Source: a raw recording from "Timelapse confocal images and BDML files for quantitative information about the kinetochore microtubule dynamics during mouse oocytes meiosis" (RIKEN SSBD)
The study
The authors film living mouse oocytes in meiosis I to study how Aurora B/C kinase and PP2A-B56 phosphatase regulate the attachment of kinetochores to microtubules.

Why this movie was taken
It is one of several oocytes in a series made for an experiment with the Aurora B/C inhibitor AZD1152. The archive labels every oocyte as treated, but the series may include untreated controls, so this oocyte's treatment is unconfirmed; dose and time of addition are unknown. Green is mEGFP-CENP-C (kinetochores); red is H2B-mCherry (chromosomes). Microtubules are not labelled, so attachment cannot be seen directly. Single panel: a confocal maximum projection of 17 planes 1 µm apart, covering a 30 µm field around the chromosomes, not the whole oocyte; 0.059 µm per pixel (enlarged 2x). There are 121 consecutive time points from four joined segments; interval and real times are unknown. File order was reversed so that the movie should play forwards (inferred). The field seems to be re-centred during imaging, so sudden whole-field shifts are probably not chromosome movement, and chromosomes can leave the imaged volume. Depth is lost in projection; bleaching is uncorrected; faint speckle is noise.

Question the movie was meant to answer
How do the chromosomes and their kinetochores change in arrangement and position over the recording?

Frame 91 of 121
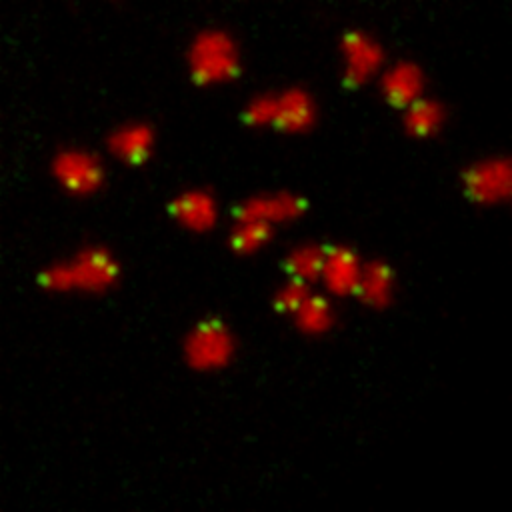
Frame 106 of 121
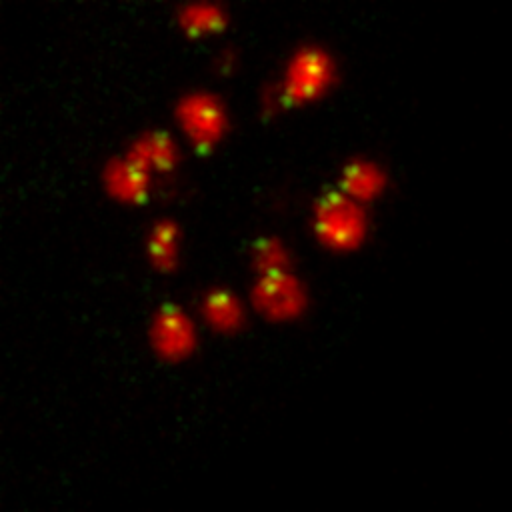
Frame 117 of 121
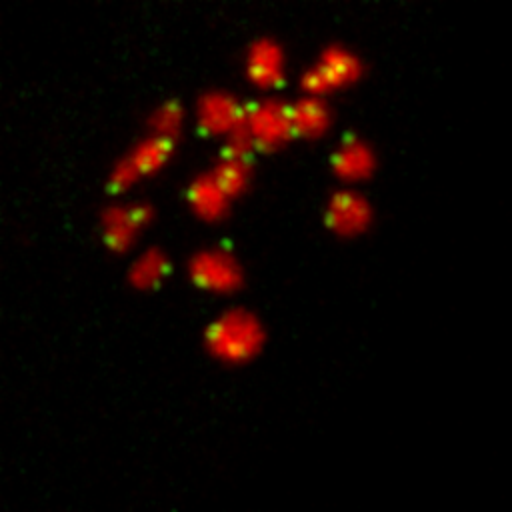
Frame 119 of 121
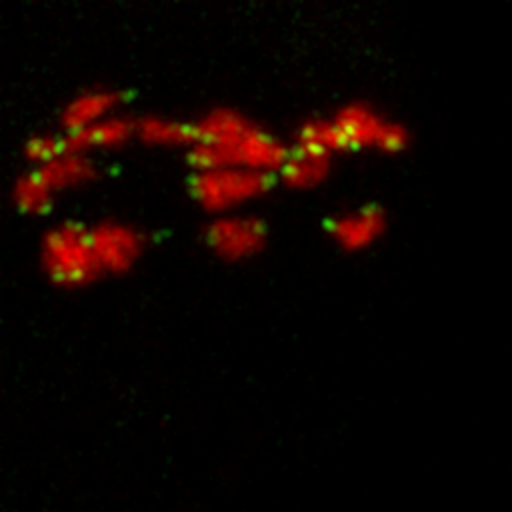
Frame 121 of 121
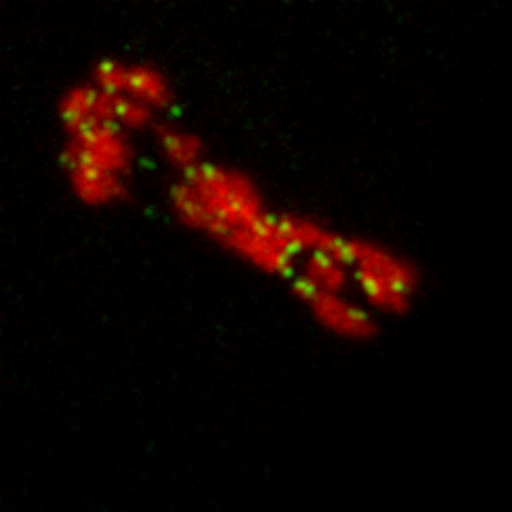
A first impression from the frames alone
CENP-C spots lie beyond visible chromatin and point toward the middle of the array from an end clump. Seen: a few CENP-C spots sit up to about 1.4-1.5 µm from the H2B edge, on the side of the end clump facing the middle, against at most about 0.6 µm in earlier frames examined. Known: pericentromeric chromatin can stretch when a kinetochore is pulled. Inference: if the clump lies near a pole, these kinetochores may be pulled toward the opposite pole while the chromatin is held back, as in late or merotelic attachment. Thin, stretched centromeric chromatin could fall below H2B detection. Detached CENP-C, or kinetochores of chromosomes partly outside the volume, are alternatives.

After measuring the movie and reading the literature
Three kinetochore sites drawn out from a chromosome clump
In the last three frames of one of four mouse oocyte movies, about three of some 40 kinetochore spots sit roughly 0.5-1.5 µm outside the bright chromatin of a clump at one end, mostly facing the middle, as if their centromeres were being stretched; what pulls them cannot be seen.

What could not be tested comes first: single planes, microtubules and satellite DNA are missing, so the cause of what follows is inference. A maximum projection cannot hide chromatin inside the volume, but it cannot show chromatin outside it, and smoothing before projection could weaken a thin thread. A projection of a chromosome cut by the volume could therefore produce part of the finding.

In the last three frames the scattered bivalents of this oocyte are drawn into a long array with a clump at one end. Nine of 124 CENP-C peaks there lie 0.45-2.2 µm from chromatin, against 0 of 3387 in frames 25-118. These are repeated views of about three structures among some 40 spots. In 9 of 10 views they point toward the middle of the array; A at 120 does not, and B1 at 121 is about as close to the other group.

'Beyond visible chromatin' needs narrowing. With a very faint H2B edge the count drops from 9 to 4 and then 1 of 124, still 0 of 3387 before. Five of eight spot views have more H2B than 99% of pixels at the same distance from chromatin, more than any of 47 isolated green peaks; three views do not. At 119 tapered chromatin cones point at A and B. The spots mostly sit on faint, drawn-out chromatin, which favours stretch over detachment. With a stricter 40% edge earlier frames and L12 also score, so the effect is specific only at the middle and fainter edges.

L6 and L8 divide cleanly, with kinetochores at the chromatin edge. L12 resembles this oocyte: dispersed bivalents stretch together, form two masses with a bridge and collapse. Failed cytokinesis under Aurora B/C inhibition is known in mouse oocytes, so both may be treated (inferred). Yet none of the three other movies repeats the spots: 0/213, 1/253 and 1/552 peaks, the singles being noise.

The best reading, about 65%, is centromeric chromatin stretched at about three sites while the chromosome bulk lags. Rivals are a chromosome cut by the volume (15%), detached CENP-C (10%), and motion or noise (10%). Merotelic attachment is possible but untested. Stretch of centromeric chromatin by microtubules is established and merotelic attachment in mouse meiosis I is reported by the same laboratory. The source paper could not be opened. The observation is real, but one oocyte, three frames, and ordinary in kind.

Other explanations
1. Chromosome partly outside the 17 µm volume, about 15%. For: dim partial bivalents at 112-114 (frame 114: green 40, red 27), and z is lost. Against: A is as bright as spots on chromatin (128 against a median of 130), H2B total does not fall at 119 and 121, cones point at the spots in plane. Not excluded. 2. Detached CENP-C fragments, about 10%: fits B2; not A or most views of B1. 3. Motion between planes during rapid movement, noise or channel offset, about 10%: offset unchanged and noise too rare; motion between planes cannot be tested on projections. 4. Within the leading explanation, merotelic and late correct attachment cannot be separated. The B1-B2 distance (about 0.6 then 0.9 µm at 119-120) would fit separating sister kinetochores but rests on a spot at the noise limit. 5. At 121 B1 could belong to the central group.

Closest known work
Nearest opened: PMC12457643 (passages; same laboratory, mouse oocyte meiosis I): merotelic attachments favour the outer spindle region. Same: meiosis I, outlying chromosomes. Differs: Kif11 dosage, fixed cold-stable microtubules; no off-chromatin kinetochores in the passages read. PMC5966435 (passages): kinetochore microtubules stretch centromeric chromatin in human mitosis; the same kind of process, another cell. PMC3937256 (passages): AZD1152, ZM447439 and AURKC-DN give cytokinesis failure and misaligned chromosomes in mouse oocytes; no live centromere stretch in the passages. PMC7363986 (passages) summarises Yoshida et al. 2015. PMC6680117 (passages): merotelic or lateral attachments at metaphase II. PMC4125069 (abstract only): pulling stretches centromere chromatin and elongates kinetochores. Left as new: only a live view of about three such sites during a probably failing meiosis I division.

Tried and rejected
Channel offset and random speckle as the cause. Bleed-through as the sole source of red under A and B1. Normal division appearance (L6, L8). Repeat in L12 at this edge setting: not found. Not possible: single z-planes, tubulin, satellite DNA, motion between planes. Not attempted: tracking each bivalent from 118 to 119, where the array reorganises; an elongated spot at 118 (0.25 µm off) may be a precursor but is unlinked.

